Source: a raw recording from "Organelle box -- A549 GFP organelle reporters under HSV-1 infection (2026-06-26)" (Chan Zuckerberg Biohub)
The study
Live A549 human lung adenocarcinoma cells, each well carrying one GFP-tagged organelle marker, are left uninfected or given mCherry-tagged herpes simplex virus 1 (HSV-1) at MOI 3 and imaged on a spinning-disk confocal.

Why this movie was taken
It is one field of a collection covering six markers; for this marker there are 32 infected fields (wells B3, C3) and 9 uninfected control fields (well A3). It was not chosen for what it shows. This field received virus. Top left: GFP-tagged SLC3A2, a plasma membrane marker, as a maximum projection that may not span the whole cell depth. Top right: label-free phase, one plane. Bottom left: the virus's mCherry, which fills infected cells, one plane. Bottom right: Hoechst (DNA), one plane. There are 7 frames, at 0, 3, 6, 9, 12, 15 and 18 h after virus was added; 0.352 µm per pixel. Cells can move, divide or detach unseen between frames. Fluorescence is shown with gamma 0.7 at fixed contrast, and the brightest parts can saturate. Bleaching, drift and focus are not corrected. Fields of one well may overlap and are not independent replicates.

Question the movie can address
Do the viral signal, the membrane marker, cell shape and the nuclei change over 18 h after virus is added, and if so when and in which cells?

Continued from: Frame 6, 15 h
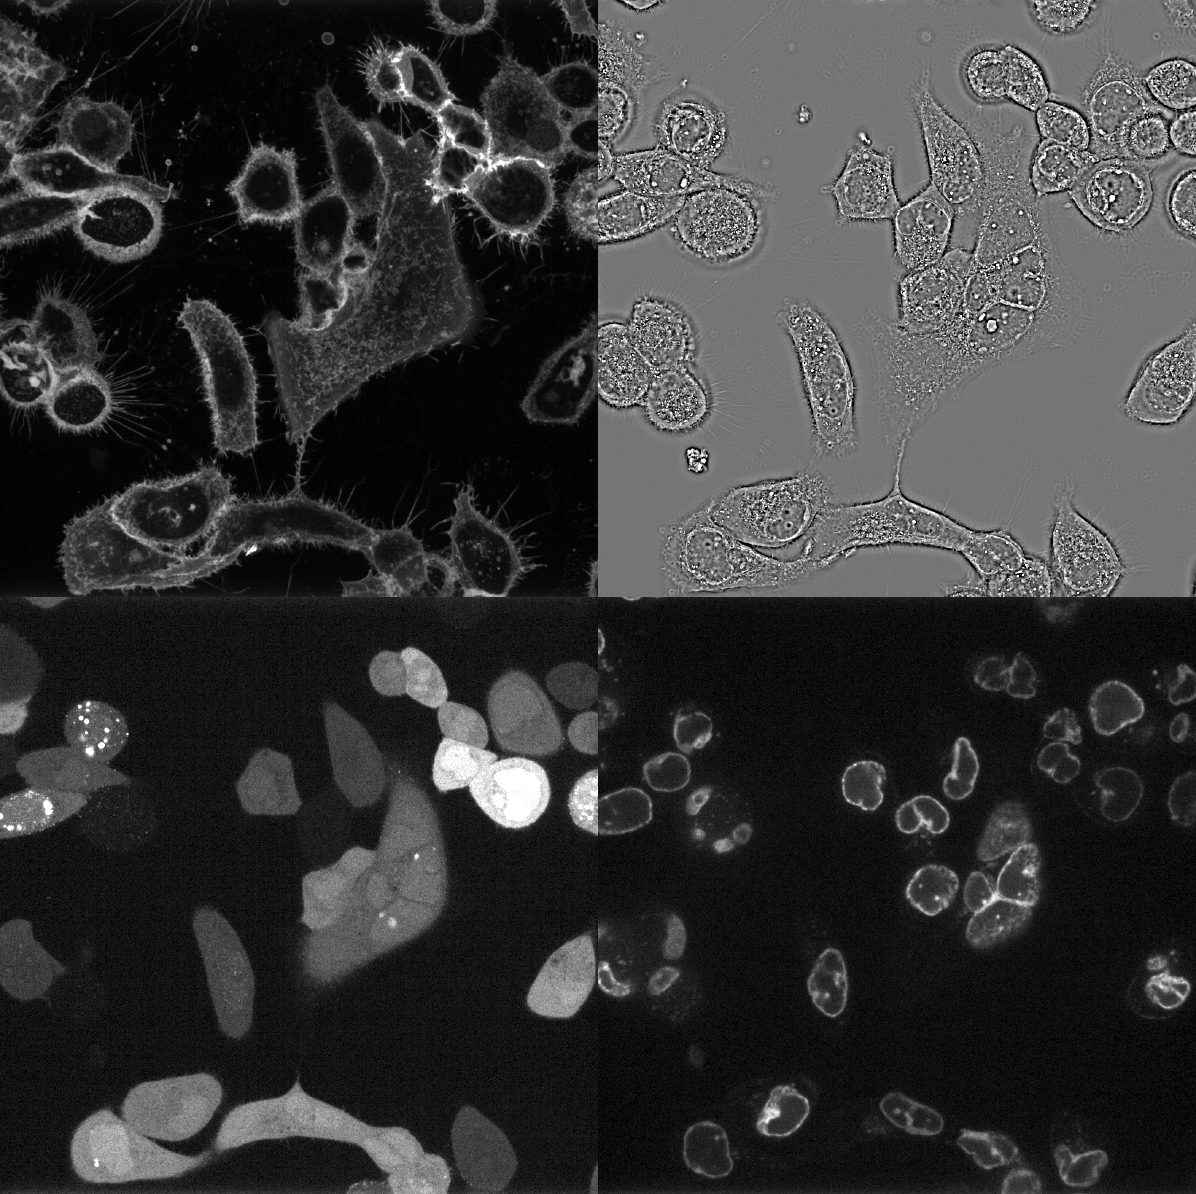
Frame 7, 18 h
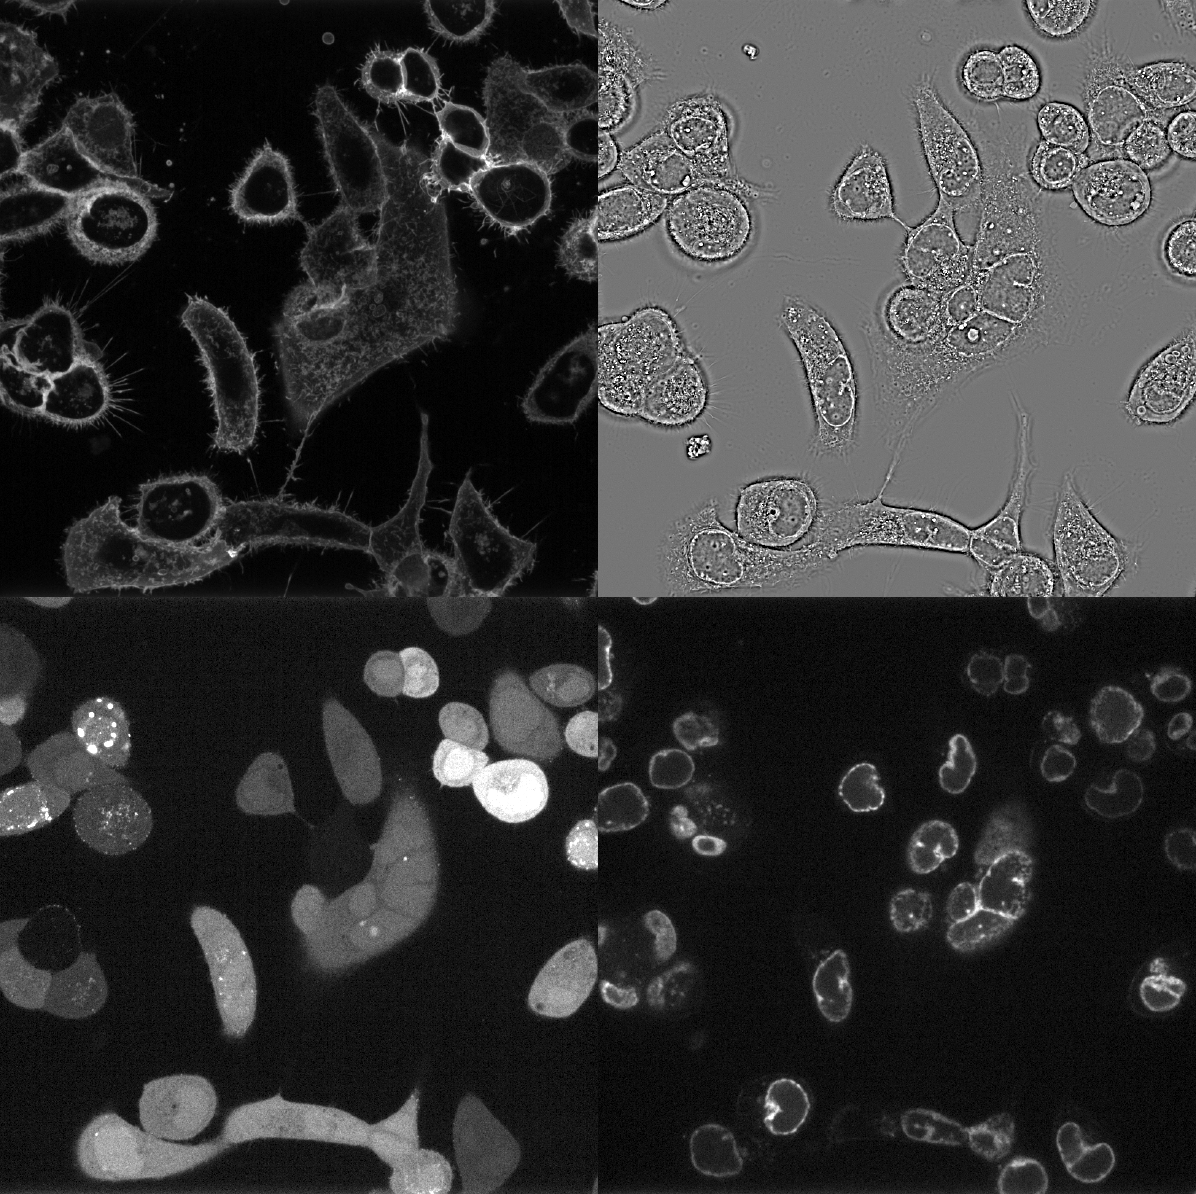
Viral gene expression is still recruiting late cells at 18 h. The central elongated cell brightens sharply, and mCherry rises about threefold in the left cell with several nuclear bodies, whose SLC3A2 rim stays intact, so it is still making reporter rather than visibly dying. In the left cluster, one of the two cells that contracted at 12 h also becomes clearly positive. The other stays close to background, a dark round cell fringed by mCherry puncta and pressed between positive neighbours, so contact with infected cells has not been enough to raise its reporter.

The multinucleate cell has probably absorbed its left neighbour. The neighbour's brighter, angular cytoplasm has disappeared. What remains is a nucleus-sized mCherry body that coincides with the neighbour's Hoechst-stained nucleus and is about as bright as the multinucleate cell's own nuclei, in cytoplasm that now matches the large cell's, while the bright SLC3A2 folds have faded. This supports fusion and mixing, though phase still shows a round outline, so a shrunken overlapping cell remains possible. The cell above is only weakly mCherry-positive and so has not visibly mixed.

Cell shape still does not follow the reporter: one positive cell along the lower edge rounds up while another sends out a long process. The brightest cell keeps a thin Hoechst crescent beside its strong nuclear-region mCherry, consistent with displaced chromatin.

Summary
HSV-1 turns each nucleus into a site of viral DNA replication, and in this A549 sheet that takeover was staggered. At 0 h the cells were flat, mostly joined, and at least one was in mitosis. A minority had contracted by 3 h, before any mCherry. By 6 h about seven cells expressed the reporter and the sheet was separating, leaving retraction fibres and SLC3A2 rims around thicker cells. About 18 cells were positive at 9 h and 25 at 12 h, and late cells were still switching on at 18 h. Onset differences of more than 3 h are known from other HSV-1 work [PMC5671993]. From 6 h, and more widely later, Hoechst retreated to nuclear rims and strands, as expected if replication compartments displace host chromatin [PMC6832731]; no viral replication marker confirms this here. By 9 h a broad cell with about four nuclei had formed, probably by fusion. It stayed flat, and by 18 h it had probably absorbed its left neighbour. Other cells re-spread or grew processes, so contraction was not a one-way route to death.

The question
Yes for timing, and largely for cause. All four features change. mCherry first appears at 6 h, then spreads and brightens in most cells through 18 h. Contraction begins in a minority at 3 h and is widespread at 6 h; a flat left group follows at 12 h. The SLC3A2-covered area falls from about 83% at 3 h to 60% at 6 h and 36% at 18 h. SLC3A2 redistributes from broad surfaces to rims, folds and internal clumps, but changing cell height prevents a claim about total protein. Clearly hollow nuclei rise from none at 3 h to about a fifth of measurable nuclei at 6 h and most at 18 h. In three uninfected fields no mCherry appears, cells spread from about 57% to 89–99% cover, and hollow nuclei stay at 0–4%, so dispersal and nuclear hollowing go with infection rather than culture or imaging. Two other infected fields, one from another well, repeat the pattern. The controls share one well, and some reporter-negative cells here also contract or change nuclei, so the cause in any single cell stays open; three-hour gaps blur identity.

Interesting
1. The multinucleate cell (9–18 h) stays spread while many neighbours round up, and the weakly mCherry-positive cell above it remains separate. Fusion may depend on the partner's infection state or surface glycoproteins. I am fairly confident of multinucleation and somewhat less so of the later fusion, although the neighbour's reporter level evened out with the large cell's by 18 h. Faster imaging with a two-colour cytoplasmic mixing assay, with and without gB or gD blockade, would test it.

2. That same cell above has a crescent nucleus with a Hoechst rim at 9 h, when its mCherry is at background, and a hollow one at 12 h, when mCherry is only just detectable; the reporter then creeps up to 18 h. Infection may reorganise chromatin before the reporter is detectable, or stress may come first. The order is clear, its cause is not. ICP4 and ICP8 staining would separate these.

3. Two upper-left cells carry bright mCherry puncta from 9 h, while their cytoplasm is dim. In the lower one most lie within the outline of the hollow nucleus, often along its Hoechst rim; in the upper one they are split between nucleus and cytoplasm. Nuclear viral assemblies or reporter aggregates therefore fit better than lysosomes for many of them, but one plane cannot exclude puncta above or below the nucleus. I am confident of the puncta, not their nature. Capsid labelling, LysoTracker and z-stacks would help.

